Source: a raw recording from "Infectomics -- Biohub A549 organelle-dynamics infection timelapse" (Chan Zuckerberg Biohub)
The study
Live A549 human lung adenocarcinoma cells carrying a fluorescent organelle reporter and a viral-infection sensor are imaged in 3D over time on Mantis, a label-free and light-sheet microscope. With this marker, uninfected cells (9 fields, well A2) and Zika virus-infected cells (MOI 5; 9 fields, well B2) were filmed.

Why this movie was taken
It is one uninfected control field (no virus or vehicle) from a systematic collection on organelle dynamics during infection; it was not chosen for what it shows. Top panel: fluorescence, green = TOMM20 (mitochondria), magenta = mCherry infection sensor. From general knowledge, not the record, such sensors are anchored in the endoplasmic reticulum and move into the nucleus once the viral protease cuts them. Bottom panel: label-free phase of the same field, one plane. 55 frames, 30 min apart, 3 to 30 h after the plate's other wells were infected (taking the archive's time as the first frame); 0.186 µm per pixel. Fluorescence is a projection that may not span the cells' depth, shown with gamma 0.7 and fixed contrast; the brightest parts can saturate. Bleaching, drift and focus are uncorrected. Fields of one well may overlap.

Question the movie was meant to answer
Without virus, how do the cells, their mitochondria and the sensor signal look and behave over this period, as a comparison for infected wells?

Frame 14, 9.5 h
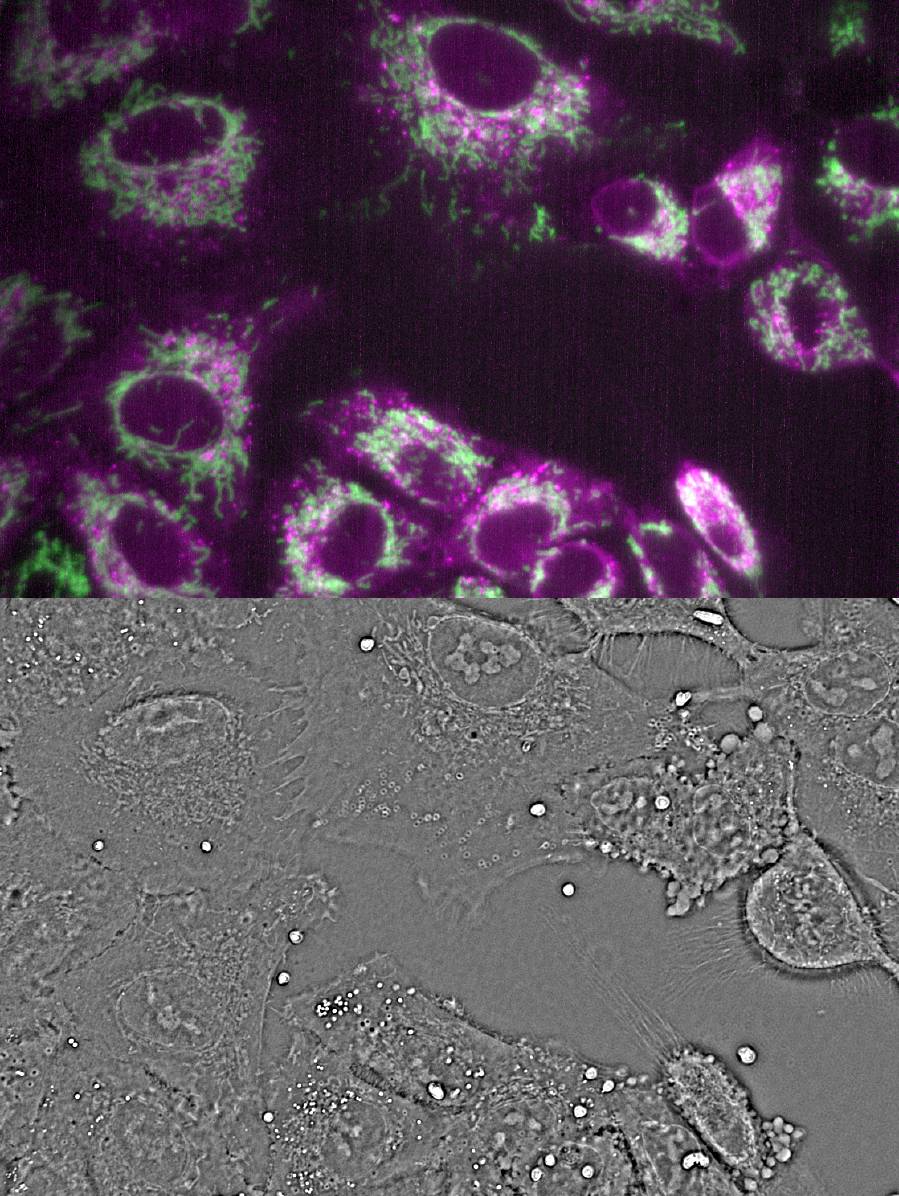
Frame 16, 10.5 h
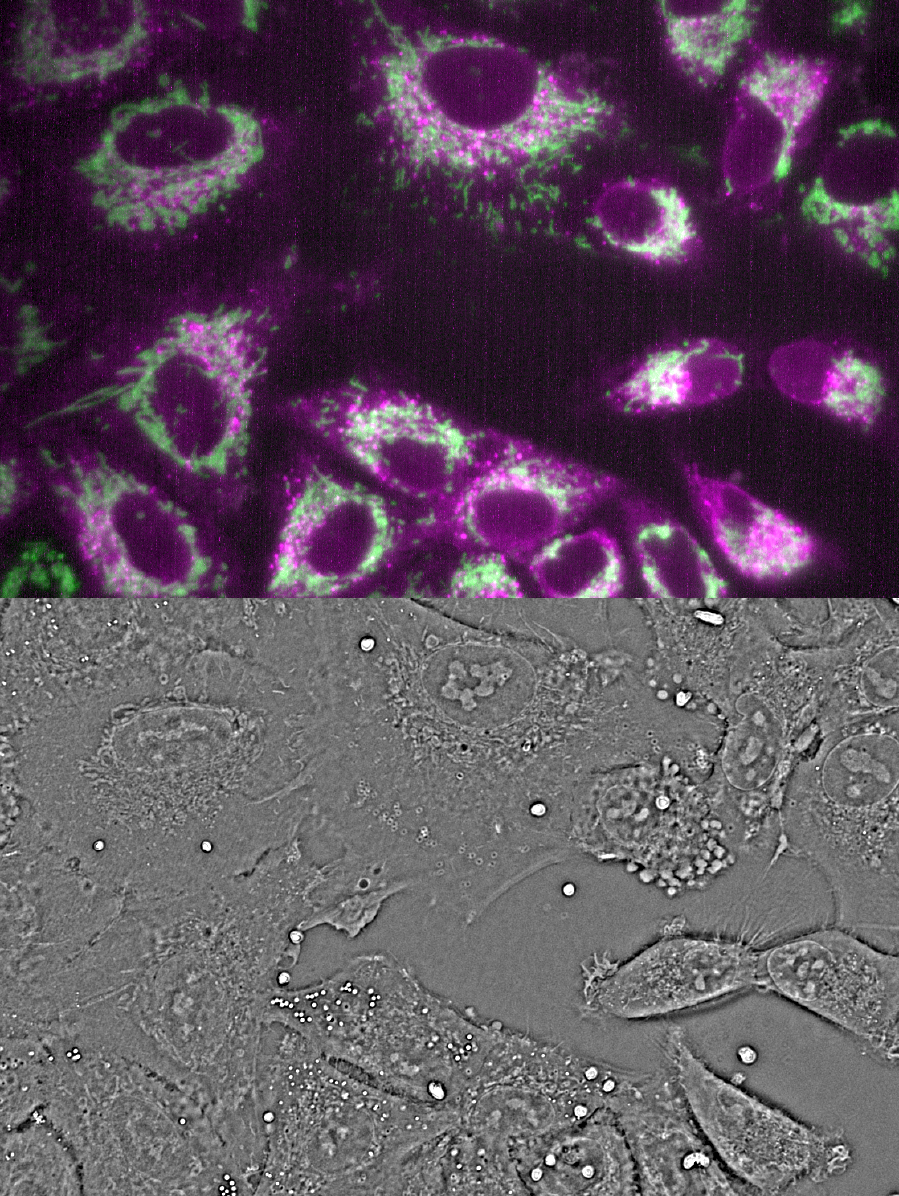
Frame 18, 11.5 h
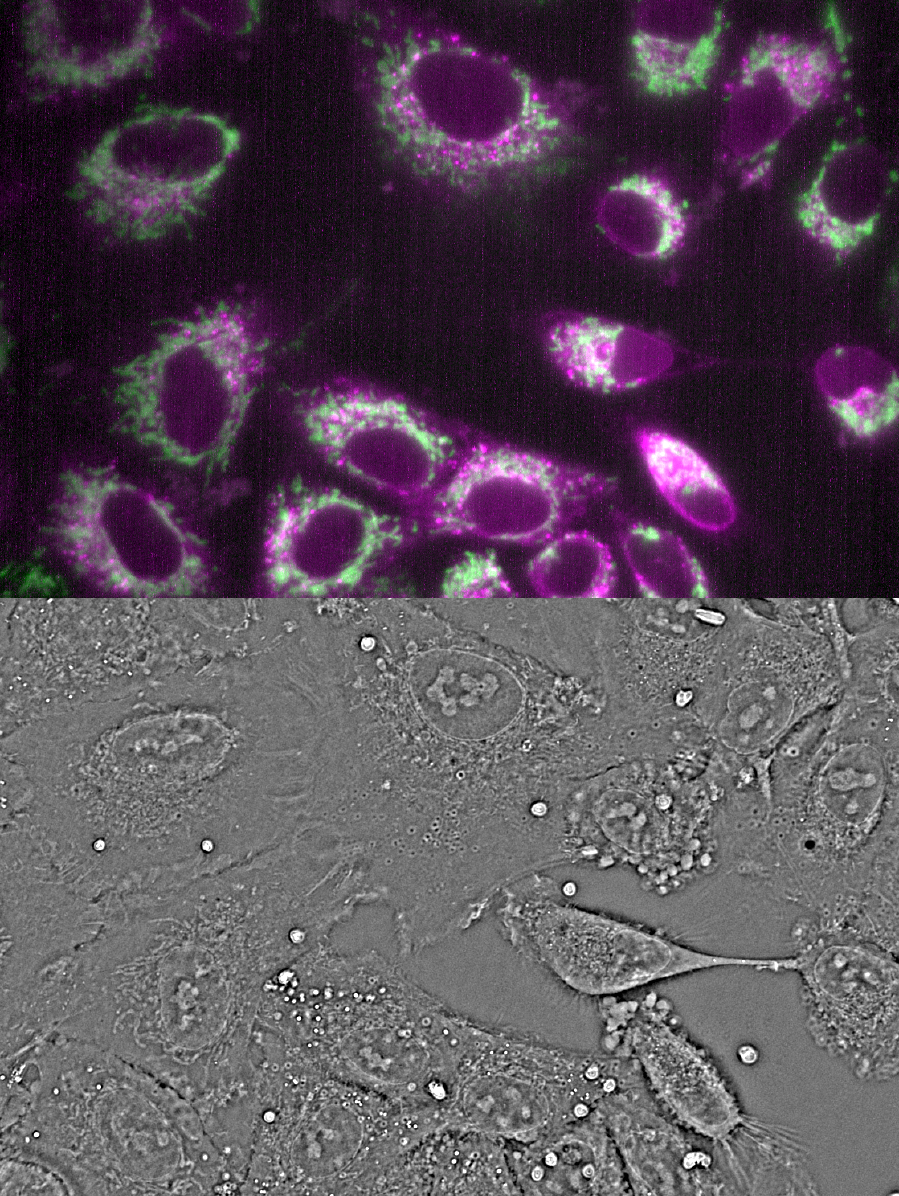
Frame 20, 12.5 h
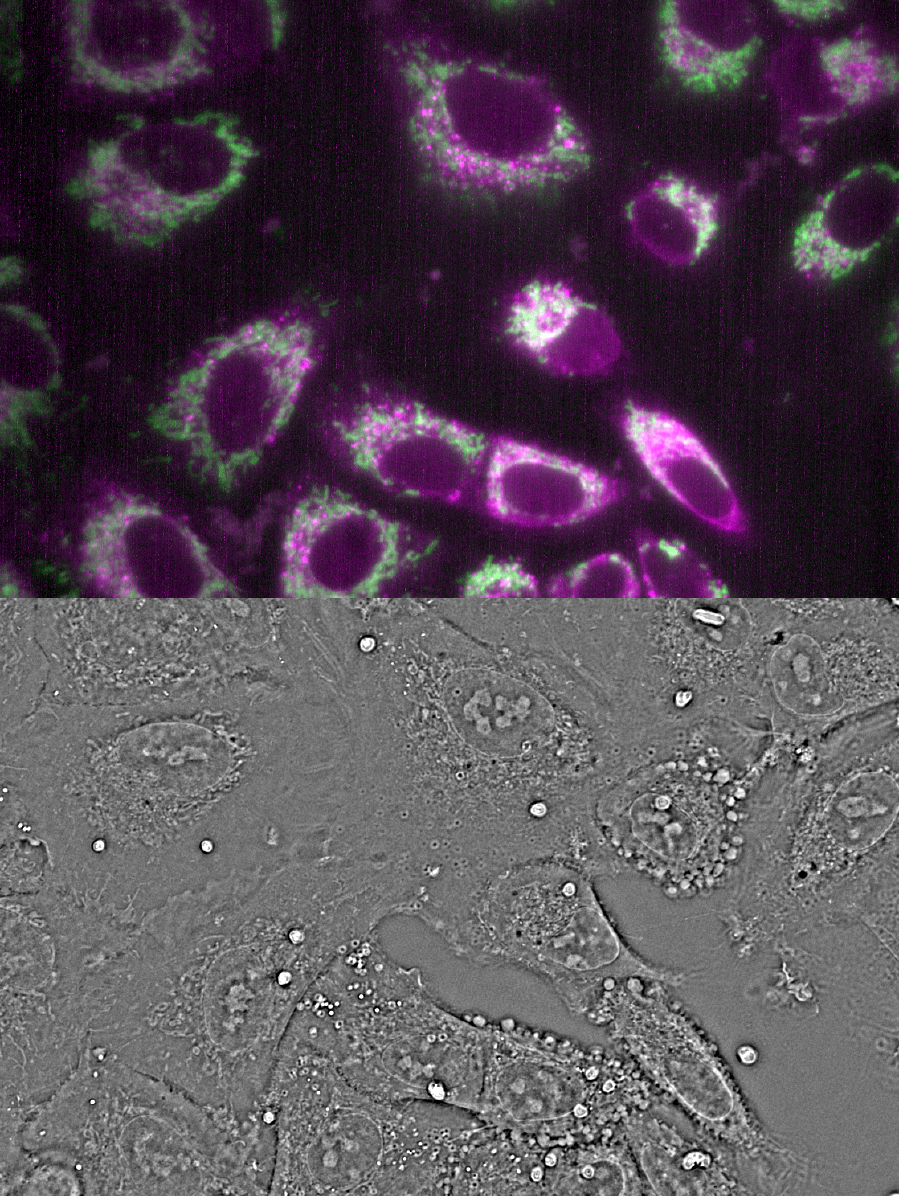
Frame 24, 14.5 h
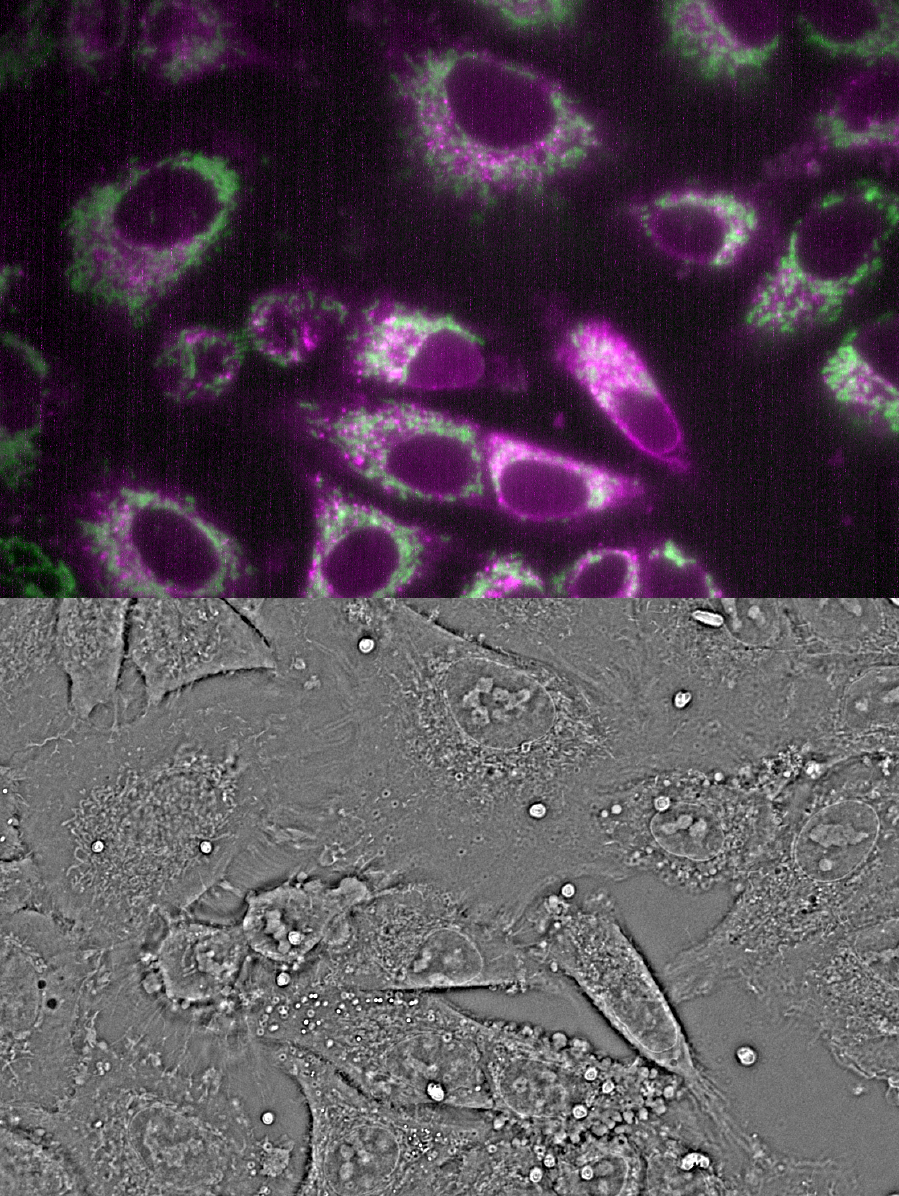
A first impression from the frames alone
One sister blebs for about 18 h while the other soon flattens. Frames: blebs cover this daughter from 8.5 h, wax and wane, and fade from 26.5 h as respreading neighbours touch it, while its nucleus and mitochondria stay intact. Known: post-mitotic blebbing usually ends as cells respread. Inference: the sisters may have inherited unequal cortical contractility or adhesion, and neighbour contact may switch it off. Sustained blebbing without death matters as a control for virus damage scoring.

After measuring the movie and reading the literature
A healthy dividing cell's daughter keeps blebbing
In an uninfected lung cancer culture, one daughter cell kept bubbling at its edge, with one near-pause, for more than 21 hours without visible death while its sister calmed within a few hours; this is one pair, and because the mother and some other cells also bubbled it looks like an ordinary variable cell state.

What could not be tested comes first: no cortical, adhesion or death marker was filmed, frames are 30 min apart, and there is one sister pair. Cause is therefore untested.

An A549 cell in an uninfected field rounds at 7.5 h and is split at 8 h. Both daughters bubble at first. The right one moves away and is mostly flat by about 12-13.5 h. The left one stays compact and keeps a fringe of spheres to the end of the film. The detector finds at least 14 large spheres around it in 43 of 44 frames, with a drop to 7 at 15 h; the sister falls from 35 to 7. Sphere positions match between frames only a little above chance (22% against 16%; fixed dust 94%), consistent with renewal but not proof. Nucleus and mitochondria look intact; nuclear sensor signal is lower than perinuclear in 11 of 12 sampled frames, the exception being just after division.

Three details change the reader's meaning. Blebs do not end at 26.5 h; clusters persist at two corners to 30 h. The mother was blebbing from 3.5 to 5.5 h, before dividing, so this is not purely post-mitotic. And contact does not switch it off: the near-pause happened beside open substrate, and strong blebbing persisted as neighbours crowded in, although neighbours' granules bias that correlation.

Blebbing is not unique to this cell. In the same field a lower cell group and a spindle-shaped cell bleb without a division just before. Of five other movies, one control holds a long-blebbing group and the one infected field holds blebbing living cells; three controls show few or none in sampled frames. Against an entirely ordinary reading, about six other divisions, followed partly and by eye, gave no daughter with obvious blebbing beyond about 4 h. The sister contrast recurred in none of the five movies, without systematic tracking.

The best reading, about 75%, is dynamic blebbing in a bleb-prone minority, probably set by how well a cell is spread. The nearest opened paper reports 0-5% spontaneously blebbing cells in untreated HT1080 cultures, linked to vimentin distribution; another shows adhesion ending dynamic blebbing in stem cells. What remains new is only the duration and the contrast in one A549 pair. Unequal inheritance is not excluded but has no support beyond that pair. The record mentions none of this.

The practical lesson is modest: in these uninfected cells, at least one blebbed for about 21 h without visible death, so blebbing alone should not be scored as viral damage.

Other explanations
1. Unequal inheritance of contractility or adhesion machinery at division (about 10%). For: sisters diverge within 3-4.5 h from similar starting counts; none of about six other divisions looked alike. Against: one pair only; both blebbed at frames 12-14; the mother blebbed; the state weakened and returned within one cell; the sisters met different surroundings. Not excluded, and no test for it could be run.

2. Neighbour contact switches blebbing off (under 5%). For: fewer free-margin blebs by eye after frame 48 when enclosed. Against: strong blebbing against neighbours at frames 31-47, near-pause at an open edge, residual blebs to frame 55, negative count/bare-area correlation.

3. Slow death, phototoxicity or imaging stress (about 8%). For: the cell stays compact, imaging is repeated, no death marker or unexposed control exists. Against: nucleus and mitochondria intact for 21.5 h, other cells blebbing in frame 1, most neighbours smooth and dividing.

4. Artefact (under 2%). The blebs are in the single-plane phase panel, so the fluorescence projection cannot create them. One plane can hide blebs above or below it, so focus or cell height may affect counts, including the frame 25 low, but nuclear outlines stay sharp there. Frames are not repeated (the cells move) and dust was masked. The 30-min sampling cannot show that blebbing was continuous between frames.

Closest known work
PMC10778383 (opened at passages) is the nearest: untreated HT1080 cultures contain 0-5% spontaneously blebbing cells among normal mesenchymal ones; blebbing correlates with perinuclear vimentin. Same: a blebbing minority among smooth cells in one untreated culture. Differs: HT1080; no sister-pair comparison or 20-h follow-up in the passages read. Left as new: only the long duration and sister contrast in one A549 pair.

PMC6414319 (opened at passages): stem cells bleb dynamically after plating and mostly stop on attachment; laminin stops it, FAK inhibition prolongs it. Same: non-lethal blebbing ended by adhesion. Differs: replating, 4-h window, other cell type.

PMC4632591 and PMC3206950 (title and opening only): oscillatory blebbing; large blebs in interphase cells.

Recalled, not tested: filamin-deficient M2 melanoma cells bleb for long periods (search in a check, none opened).

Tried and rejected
A lenient blob detector (sigma 3-6) counted granules everywhere (1352-2679 per frame) and failed to show the frame 25 pause clearly (72 against 87 and 98); dropped for a stricter one. Field-wide clustered-blob counts rise in all movies, including fields without visible bleb cells, so they are no bleb census; they were highest in the ZIKV field (181-296 from frame 28, main 90-173), which may partly reflect granules or dying cells. The turnover match was below its rotated control in some frames (28, 30, 32), so the 22/16% contrast is weak. Bleb rate cannot be measured at 30-min spacing. The bare-substrate measure confuses bare plastic with thin lamellae. Other daughter pairs were judged by eye only.

